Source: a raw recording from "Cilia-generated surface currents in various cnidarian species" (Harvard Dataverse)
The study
A survey of many cnidarian groups (corals, anemones, octocorals, jellyfish and others). Live animals were filmed after applying a concentrated suspension of fluorescent beads, to trace any water movement along the body surface and ask whether cilia drive it. There are usually three specimens or colonies per species, with no recorded treatments or controls.

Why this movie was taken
It is one recording of that survey, not selected for what it shows. It films live Gorgonia ventalina, colony #2, a sea fan octocoral (generally, a mesh of branches bearing tiny polyps), with 63-75 µm beads; when they were applied is not recorded. Magnified colour video under red fluorescence lighting: beads are bright dots, clumps or clouds, or discs when out of focus. Tissue and background tints depend on the lighting; no tissue stain is recorded and cilia are not labelled. Single view; the round black border is the edge of the optics. 321 frames, 0.1001 s apart, 0.0 to 32.0 s (one frame in 3 kept, shrunk 4.5x, margins cropped). Scale and orientation unknown; glow enlarges beads. Beads can also move by sinking, leftover flow or animal movement, or stick in mucus; whole-view shifts and focus or brightness changes can come from the camera or operator.

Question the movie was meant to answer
Do beads move along the colony surface, and if so where, in what direction and how fast?

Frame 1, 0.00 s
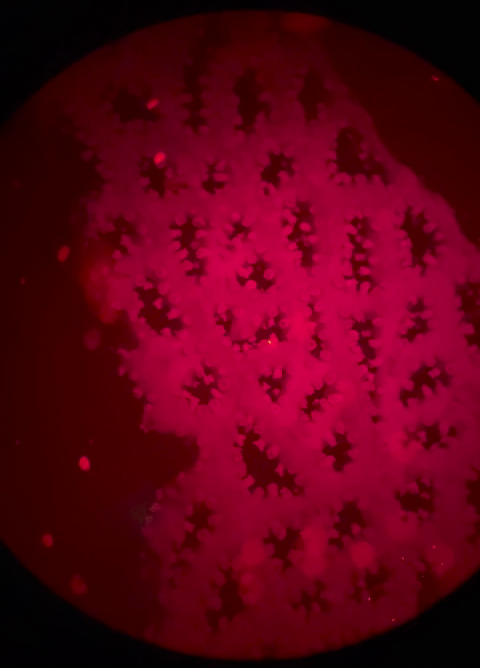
This is a living sea fan, a colony of many small polyps joined by shared tissue (coenenchyme) over a branching, flexible protein skeleton. Its branches fuse into a mesh, seen here as glowing tissue around dark openings. In the sea, ambient current passes through such a mesh and extended polyps, each with eight tentacles, intercept food. Gastrodermal canals link the polyps, and in octocorals generally a ciliated groove in each pharynx, the siphonoglyph, pumps water inside. Whether cilia also drive water over the outer surface is the question; in some stony corals they do, helping to carry mucus and particles.

Blunt knobs line nearly every opening. They are probably polyps withdrawn into, or barely protruding from, their mounds, since no spread tentacle crowns can be made out. Contraction after handling is plausible but not shown. If so, the colony is not actively feeding, though epidermal cilia could still beat.

The beads are sparse. Several blurred discs lie over the tissue and in the open water beside the ragged colony edge, most likely above the focal plane and so poor reporters of surface flow. A few sharp specks near the mesh may be closer to the tissue, but could be debris. One frame cannot reveal transport.

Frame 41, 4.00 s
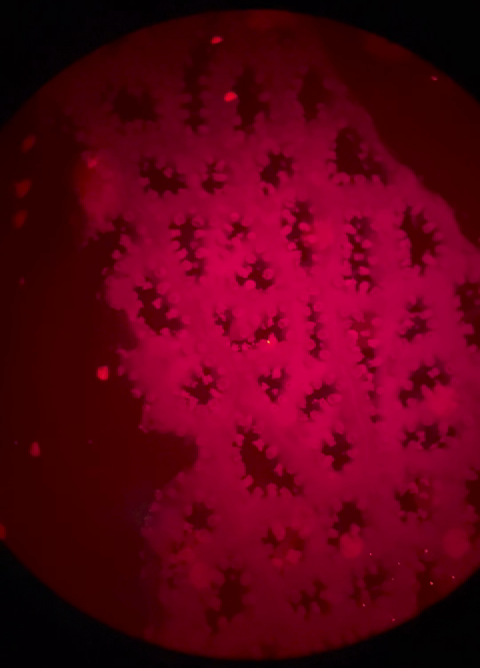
Water above the sea fan is carrying beads by bulk flow, not by ciliary transport at the epidermis that can be recognised. Over the mesh, a pair of beads travels diagonally toward the straighter colony edge, keeping its spacing and crossing openings without following polyp rows. Beads in the open water beside the ragged edge go at the same net pace, nearly a fifth of the view's width in 4 s, parallel to that edge or veering away from the colony.

On top of this drift every tracked bead, over tissue or far from it, swings to and fro in unison about 1.6 times a second, by about a twentieth of the view's width, while the mesh itself barely rocks. So regular and widely shared a motion is a slosh of the whole water body, already under way at the first frame; cilia, which act within a thin layer at the tissue, would not give it.

The diffuse glow on the ragged edge slides along and uncovers knobs and an opening, so it is probably an out-of-focus bead cloud. Near 2 s a smear passes across the mesh, displacing different parts of it in opposite senses, as a surface ripple bending the light would. The polyps show no clear opening or contraction, and a bright speck in the central mesh stays put, perhaps stuck in mucus.

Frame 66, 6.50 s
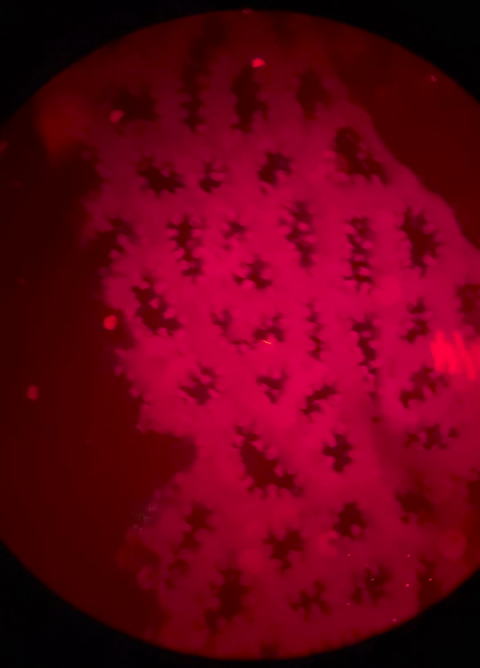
Bulk water motion above the sea fan still dominates. The pair of beads keeps its spacing and crosses openings and branches at nearly the same net pace as before, about a tenth of the view's width in 2.5 s, and it still swings in unison with beads in the open water, though slightly less widely. A freely decaying slosh, set up before the recording, fits this better than anything the colony is doing.

Beside the ragged edge, a bead and the diffuse bead cloud that overlapped it part ways: the bead heads over the colony while the cloud drifts away from it. They probably lie in water layers moving differently, rather than in one current set by epidermal cilia. Sharp specks over the opposite lower mesh shift sideways on yet another course.

Near 6.1 s the mesh smears on the straighter-edge side, and from about 6.4 s a comb of parallel bright streaks and a dark band enter there. The streaks are probably beads carried in a pipette tip and blurred by its motion, the band its shadow or dimple in the water surface, and the smear the ripples it raises. Knobs sharpen again in unchanged places by 6.5 s where the view clears, so this gives no evidence of polyp contraction.

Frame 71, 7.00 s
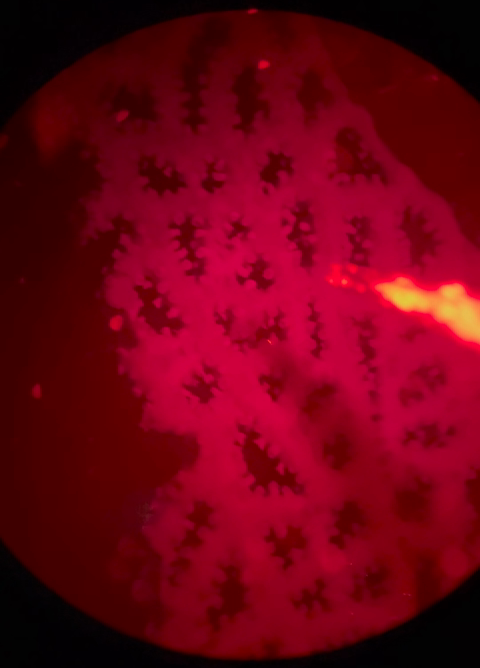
The colony is probably meeting a fresh dose of tracer rather than producing a new flow. A dense, bright bead mass, led by a few separate beads, enters from the straighter-edge side and advances about a fifth of the view's width in 0.4 s. It broadly keeps its tapered form and goes roughly ten times faster than the drifting bead pair. That fits beads held in a pipette tip, although a jet of suspension is possible; no spreading release is clear yet. The dark band crosses the lower mesh in step, probably the instrument's shadow or its disturbance of the water surface.

Where tissue stays clear, the knobs keep their outlines and show no visible withdrawal, though half a second may be too short for one. The older beads hold their gentle course, so epidermal cilia remain untested here.

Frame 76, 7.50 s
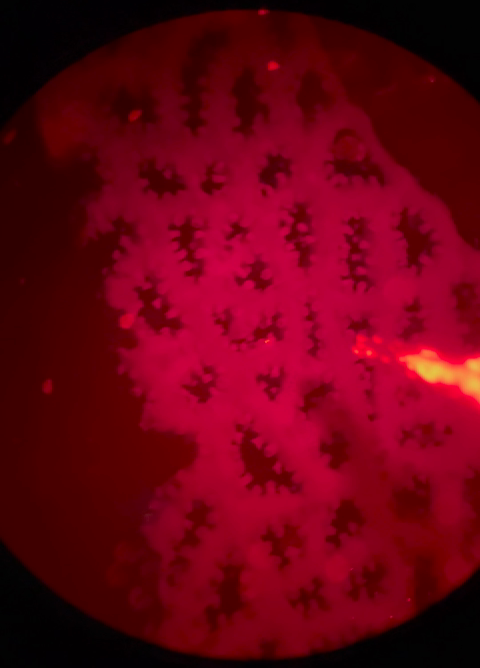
The colony has still not received an obvious dose of beads: the bright mass is almost certainly packed inside a pipette tip being aimed over the mesh. It edges forward slightly, then backs off while sweeping sideways toward the lower mesh. Even its separate leading beads keep their arrangement and, at 7.2 s, smear in parallel, so the jet considered at 7.0 s now looks unlikely. The dark band shifts and retreats with it, consistent with the instrument's shadow or its disturbance of the water surface.

The older beads over the colony and beside the ragged edge all step the same way, toward the straighter-edge side, by about a fortieth of the view's width. This is part of one swing of the 1.6-per-second slosh that was present before the pipette came, and the swing is no larger now, so the pipette is not needed to explain it. The mesh barely moves. Polyp knobs uncovered by the tip stand in their former outlines, with no visible contraction. Epidermal ciliary transport remains unresolved.

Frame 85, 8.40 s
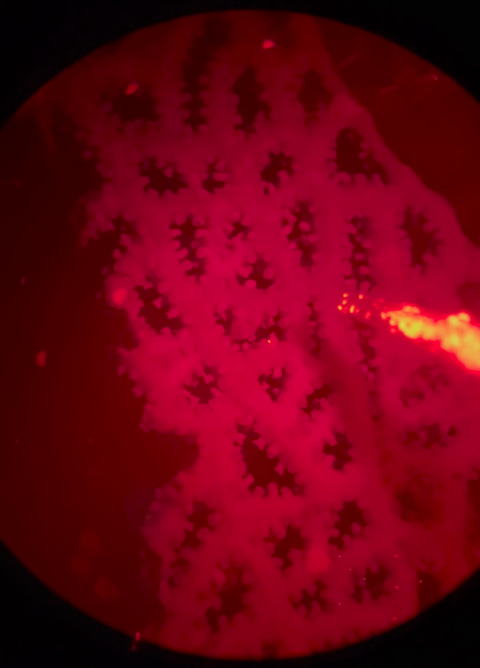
The water above the sea fan keeps sloshing as one body while the pipette tip is positioned, so these bead movements still say nothing about the epidermal cilia. Older beads over the mesh, over the ragged edge and in the open water swing together about once every 0.64 s: they move away from the lower mesh until about 7.8 s, slip back, then advance again by 8.4 s. Averaged over the swings their net drift is small, a fiftieth to a twenty-fifth of the view's width in 0.9 s. The rhythm is the one seen since the start and its width is slowly shrinking, so it is a damped swing of the water in the dish rather than stirring by the tip. Ciliary flow would normally be steadier and vary with surface position.

The tip sweeps back from the lower mesh, and its leading beads sharpen into points, probably as it descends toward the focal plane near the tissue. They keep their cluster, so no release is visible. The polyp knobs hold their outlines despite the tip's approach, with no visible contraction, though withdrawn polyps would have little left to retract.

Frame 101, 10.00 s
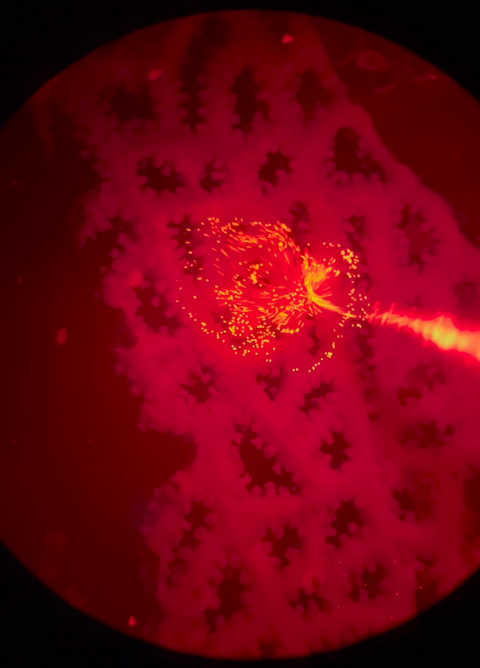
The sea fan now clearly receives its bead dose, and the pipette, not the epidermal cilia, sets nearly all of the motion. A small puff leaves the tip by 9.2 s, a stronger jet follows at about 9.5 s, and a third burst is fanning out at 10.0 s. Beads from the second advance about a fifth of the view's width in 0.2 s, then slow sharply as the jet loses momentum. They spread radially across branches and openings alike, without following polyp rows.

The new beads are in sharp focus, and between jets the first-puff beads hold almost still while the blurred older beads keep swinging with the slosh. They have therefore probably been laid into the slow water just above the tissue, consistent with the tip's descent, whereas the older beads ride higher in the moving water. That is the layer where ciliary flow would be felt, although entry into the openings is not yet visible.

The knobs show no clear withdrawal; the mesh's dimming is probably an exposure change. Ciliary transport becomes testable only once the jets' momentum fades.

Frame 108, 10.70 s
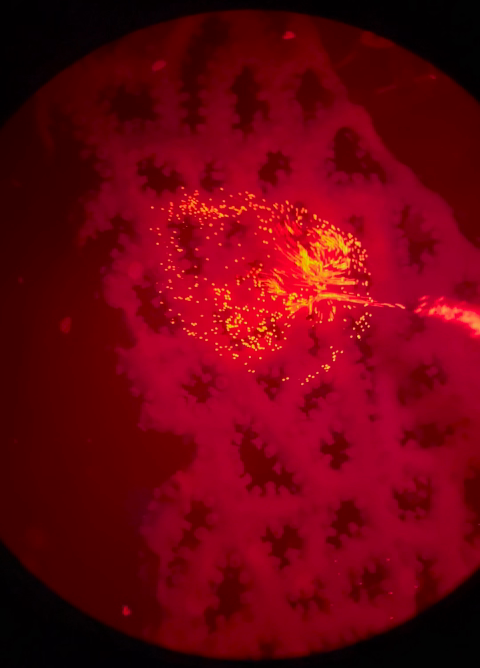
The sea fan receives another pulse of tracer, and pipette momentum, not cilia, still drives the bead motion. After the burst seen at 10.0 s, beads keep spreading but lose most of their speed within 0.1 to 0.2 s, and by 10.4 s nearly all stand as sharp points, many in a loose rim around a thinner centre. A weak puff at 10.5 s and a strong jet at 10.6 s then fan out, with streaks curling toward the straighter colony edge by 10.7 s, while most of the far rim barely moves.

So quick a stop suggests these beads have little background current to ride. Near 10.3 s beads in the middle of the patch hardly shift while the blurred older ones swing on with the slosh, so the fresh beads probably lie deep, in the slow layer by the tissue, and any ciliary drift there must be slow beside the jets. The far and upper rims still spread outward at this moment.

First-puff beads creep outward, toward the lower mesh, displaced by the new bursts. The visible polyp knobs show no contraction, and beads clustered over openings are not evidence of capture.

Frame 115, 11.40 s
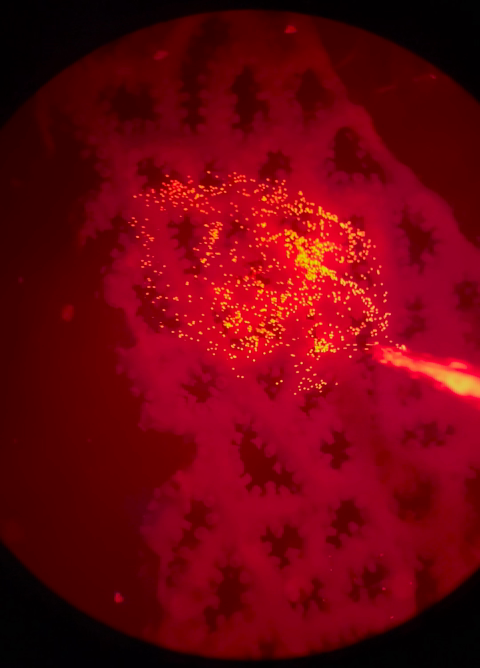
The sea fan's bead patch is still being shaped by the pipette, with no separable ciliary contribution. The strong burst loses its momentum by about 10.9 s, its streaks shrinking to points. The tip then shifts toward the lower mesh, and at 11.1 s a further burst splits against the patch: one arm curls back into the earlier beads, and a weaker part forms a small cluster toward the lower mesh, which nearly stops by 11.4 s.

Earlier beads are pushed aside: the patch's far and upper margins move outward by roughly a twenty-fifth of the view's width, while the rim nearer the straighter edge bulges that way. This spread crosses branches and openings alike, as expected of water displaced by injection rather than of currents guided by polyps. Distant older beads drift mainly away from the lower mesh and keep up their shared swing, which the bursts have not widened.

Visible polyp knobs keep their outlines, showing no contraction in response to the repeated pulses.

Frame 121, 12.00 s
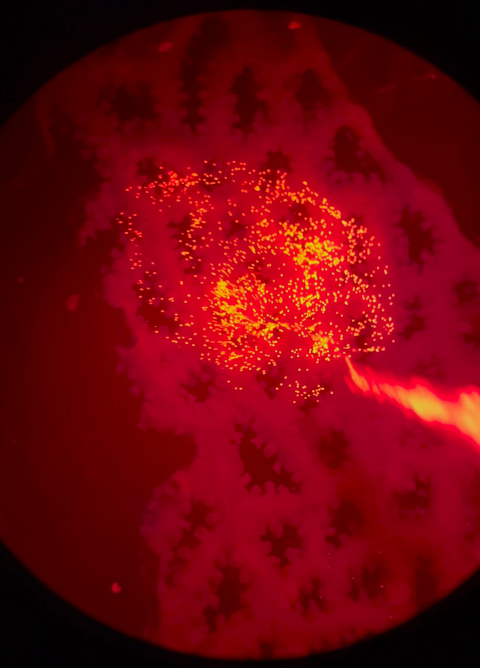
The sea fan receives two more jets of tracer, and pipette momentum still sets the main bead motion. One burst leaves by 11.5 s and slows to points by 11.7 s; a second follows at 11.8 s, aimed more toward the ragged edge, and its streaks are already shortening at 12.0 s as the tip draws back.

The earlier patch keeps being pushed outward, by about a fortieth of the view's width at its far rims. Its lower rim edges toward the lower mesh while distant older beads shift the opposite way, so injection again adds to shared sloshing. One compact bead cluster near the tip hardly moves though both jets pass across it, probably because it lies at another depth; sticking to mucus is possible but unproven.

The openings beside the pipette blur without any traceable polyp movement, so the instrument or its distortion of the water surface is a likelier cause than polyp expansion. Clear knobs elsewhere keep their outlines, and ciliary transport remains untested.

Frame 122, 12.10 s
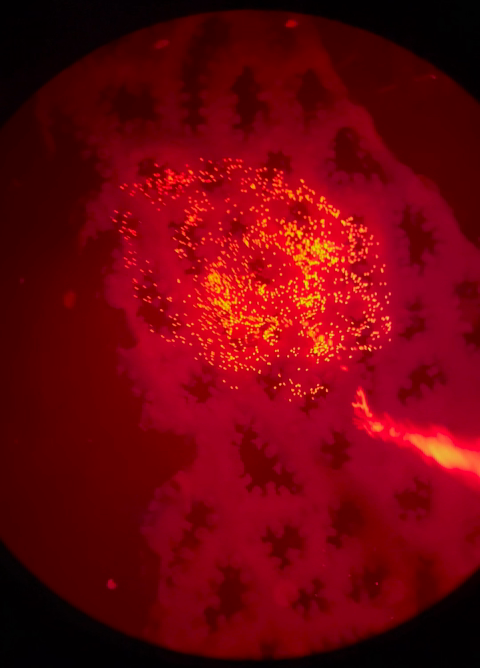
The water above the sea fan moves unevenly over the bead patch, so depth and distance from the tissue, not the epidermal cilia, probably decide which beads shift. Beads toward the ragged edge and along the upper rim step toward the ragged edge by just under a hundredth of the view's width, and a distant older bead in open water moves likewise and slightly away from the lower mesh, in its regular swing. The patch's centre and the rim nearer the straighter edge stay put in the same tenth of a second. The moving beads probably lie higher in the sloshing water or still carry displacement from the last jet, whose streaks have shrunk to points; the still ones probably lie in the slow layer close to the tissue.

The pipette tip withdraws, leaving a faint blurred speck behind. The compact cluster and a nearby pair beside it hardly move, as the rest of the patch's centre does, so neither mucus adhesion nor a wake from the tip need be invoked.

Openings beside the tip sharpen again with their knobs still projecting, supporting optical distortion over polyp expansion.

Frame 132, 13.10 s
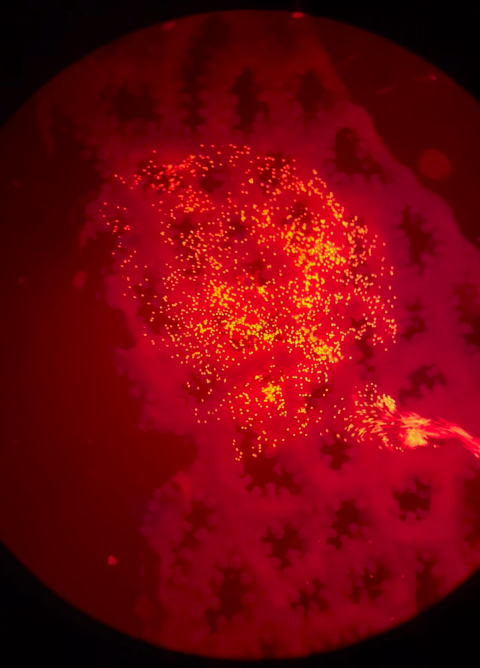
The sea fan's bead patch is extended toward the lower mesh by more injections, and pipette momentum still hides any ciliary transport. A strong jet leaves at 12.2 s, fans out near the patch's lower rim, and has shrunk to points by about 12.4 s with a thin strand marking its path. The tip draws back, then a small puff appears by 12.8 s and stronger discharge is still streaming at 13.1 s.

The dense head of the 12.2 s jet barely shifts over the next 0.7 s, so any net current at that spot is weak. Elsewhere the patch loosens outward, its far rim by only about a fiftieth of the view's width. A distant bead in open water drifts about a twenty-fifth away from the lower mesh, swinging forward and back every 0.64 s as it goes. That stop-and-go is the slosh present since the start, with its rhythm unchanged by the discharges; it is neither a pulse from each jet nor a steady ciliary flow.

As the tip's shadow retreats, lower openings clear with their knobs still projecting, so no polyp contraction is evident.

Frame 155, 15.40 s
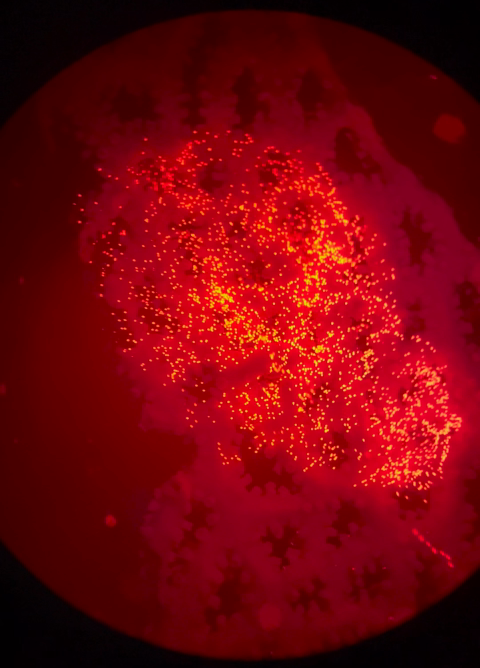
The sea fan gets its last visible tracer by about 14 s, and many of its new beads already lie close to the tissue. Small puffs beside the 13.1 s jet slow and form a second lobe over the lower mesh, then no fresh stream appears. From 14.2 s a stray arc of beads moves back toward this lobe while the lobe's rim shifts out to meet it, and they have largely merged by 15.0 s.

Two blurred open-water beads on opposite sides of the colony drift away from the lower mesh by about a twentieth to a tenth of the view's width, swinging together in the 0.64 s rhythm that began before the injections. Sharp beads over branches swing only about a seventh as far, in step with the slight rocking of the mesh itself. They must lie on the tissue or in the slow water against it, not in a floating layer. They still creep as the jets' momentum fades, so ciliary drift is not yet separable.

The patch loosens at its ragged-edge rim by about a thirtieth of the view's width, yet its main clusters persist. A single file of beads trails from the lobe, perhaps strung in the tip's wake or on mucus. Visible knobs show no contraction.

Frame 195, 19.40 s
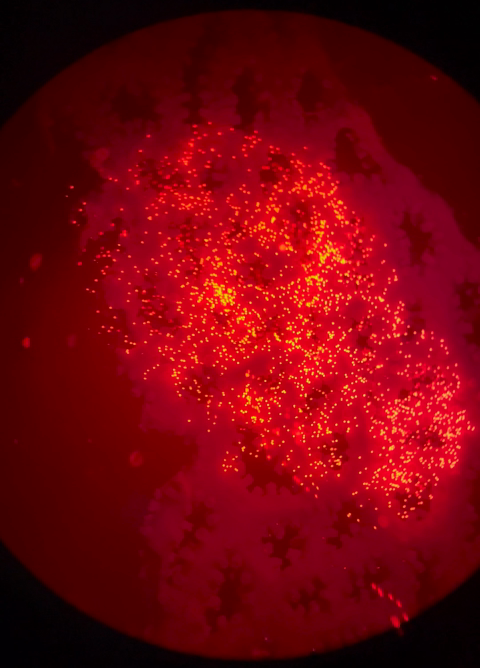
With injection over, beads settle onto the sea fan's branches while the water above keeps drifting and swinging. Sharp beads over branches slow about threefold and swing only with the mesh, whereas those over openings keep moving at nearly their earlier pace and become scarcer relative to the branches. That difference is what tissue underneath would make: branches stop sinking beads and openings let them pass, so some tracer has probably reached the epidermis, its polyps and its mucus. Blurred beads among the lobe's sharp ones slip toward the lower mesh, some perhaps sinking.

Blurred open-water beads are still in free water. They move away from the lower mesh, one by about a sixth of the view's width in 4 s, still swinging every 0.64 s, though only about a third as widely as at the start. The bead file over the lower mesh travels the opposite way at a similar pace; it bunches, then separates into two strands, making a cohesive mucus thread less likely. The moving beads therefore report residual circulation in the water column, not the layer at the tissue. Near 15.5 s beads and tissue blur together briefly, probably a shake. Polyp knobs remain unchanged.

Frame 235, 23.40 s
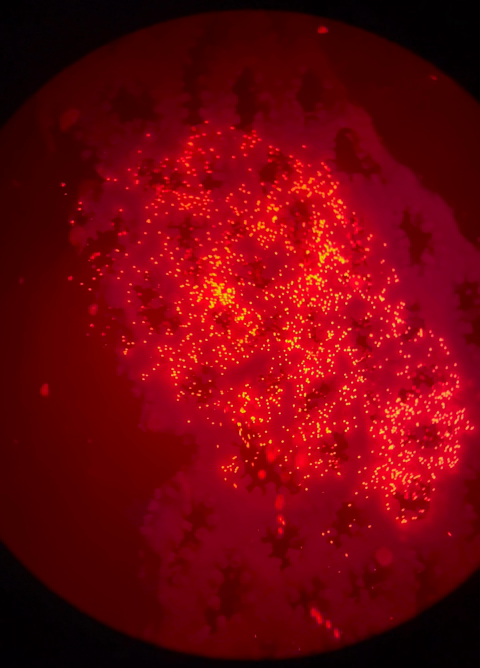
Most tracer over the sea fan's branches now lies still, consistent with beads resting on tissue, while the water around it turns slowly. A typical bead over a branch drifts by only a fraction of its own apparent width in 4 s, and its tiny swing follows the rocking of the mesh. Beads over openings go on moving about three times faster and thin out further. If the still beads touch the epidermis, no strong ciliary conveyor is carrying them; mucus could hold them, or they may be too heavy for the cilia to shift.

Above the tissue, blurred beads beside the ragged edge drift over the colony and away from the lower mesh, one by about a seventh of the view's width in 4 s. The lower bead file goes toward the ragged-edge side at nearly the same pace, a sharp bead enters from the straighter-edge side heading the same way, and a distant bead creeps inward from beyond the straighter edge. Together they resemble a slow eddy. All the blurred beads that can be followed swing more widely than the settled ones, as free water would make them.

Blurred beads also slip over a large opening, perhaps sinking. Polyp knobs remain unchanged.

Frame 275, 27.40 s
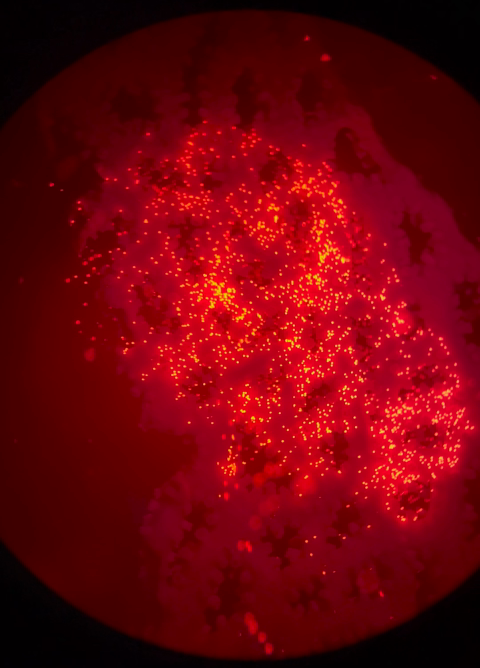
The sea fan's branches now hold most of the tracer motionless, while free beads circle around them, so no flow can be credited to epidermal cilia. Beads over branches typically shift by about a tenth of their apparent width in 4 s, and sharp beads become scarcer over the openings. Beads are therefore more likely caught on, or passing through, the mesh than held in a film above it.

The lower bead file moves toward the ragged-edge side by about a seventh of the view's width, an open-water bead beside that edge moves inward and away from the lower mesh by slightly less, and a sharp bead on the straighter-edge side crosses the lower mesh somewhat faster.

One local difference appears: sharp beads beside the large opening slide along its ragged-edge margin toward the lower mesh, and their loose column bunches into a cluster. Cilia could do this, but beads drawn through or around the opening by weak drift are as likely. Several blurred beads near that opening become broader and fainter, so they are moving farther from focus, either below the mesh or back into the water above. Polyp knobs remain unchanged.

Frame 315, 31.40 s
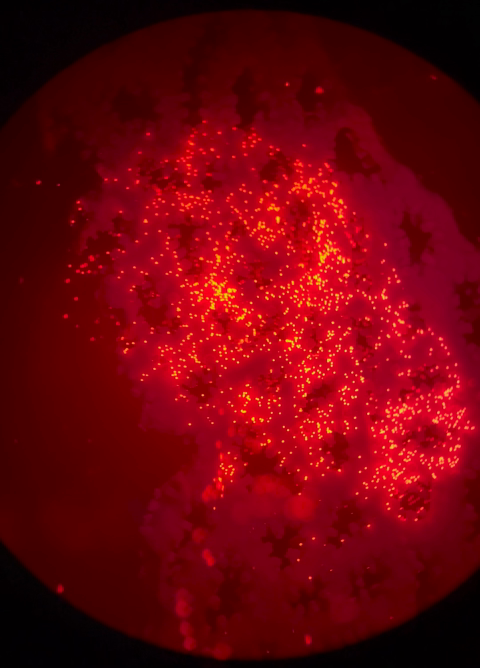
The water around the sea fan keeps its slow circulation while beads on the branches stay where they landed, so no epidermal ciliary flow can be identified. The still beads shift by about a tenth of their apparent width in 4 s, and nine in ten by less than half a width. Even the beads remaining over openings have slowed, probably those lodged on polyp knobs or lower rims: some openings are now ringed by beads around an emptier centre.

The lower bead file again moves toward the ragged-edge side by about a seventh of the view's width, and beads beyond the upper mesh drift inward over the colony by up to a tenth. Rim beads at the ragged edge creep outward by only about a fortieth. Sparse sharp beads between lobe and file barely move or slip slowly with the file, as shear just above the tissue would produce.

Beside the large opening, the bead cluster loosens into a slanted trail toward the ragged edge, so the bunching at 27.4 s was not sustained convergence. Nearby discs broaden further and now overlie or glow through a branch, so whether they are above or below the mesh is unsettled. Polyp knobs show no contraction or expansion.

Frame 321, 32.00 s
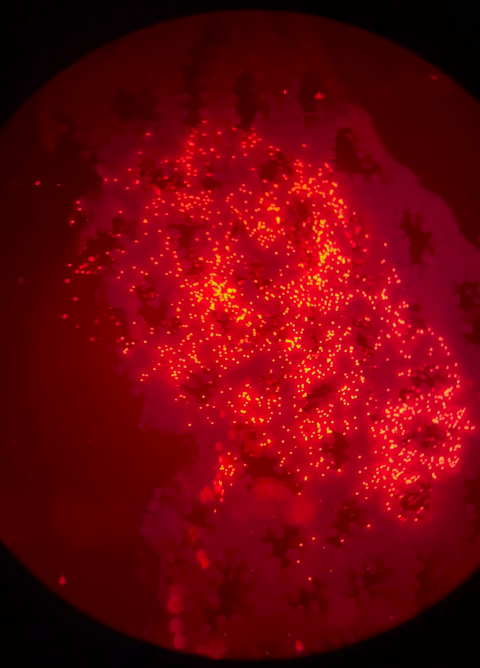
In the last 0.6 s, the water around the sea fan keeps its slow turn and no surface current attributable to epidermal cilia emerges. The lower bead file moves toward the ragged-edge side by about a fiftieth of the view's width, nearly its earlier pace, and the open-water bead beside that edge moves away from the lower mesh at a similar rate. Beads beyond the upper mesh drift inward, while beads over the branches stay fixed. Only slight slippage shows beside the large opening, too little to indicate a local ciliary stream.

Beads therefore do move past the colony, but the moving ones are in free water, swinging with the fading slosh and carried by circulation that crosses branches and openings alike. Those over branches move only with the mesh itself and have probably settled on the tissue, where nothing visibly conveys them. Weak ciliary flow remains possible: beads this large and heavy may not follow a thin ciliary layer, and mucus may hold them. Polyp knobs are unchanged, with no visible capture or contraction.

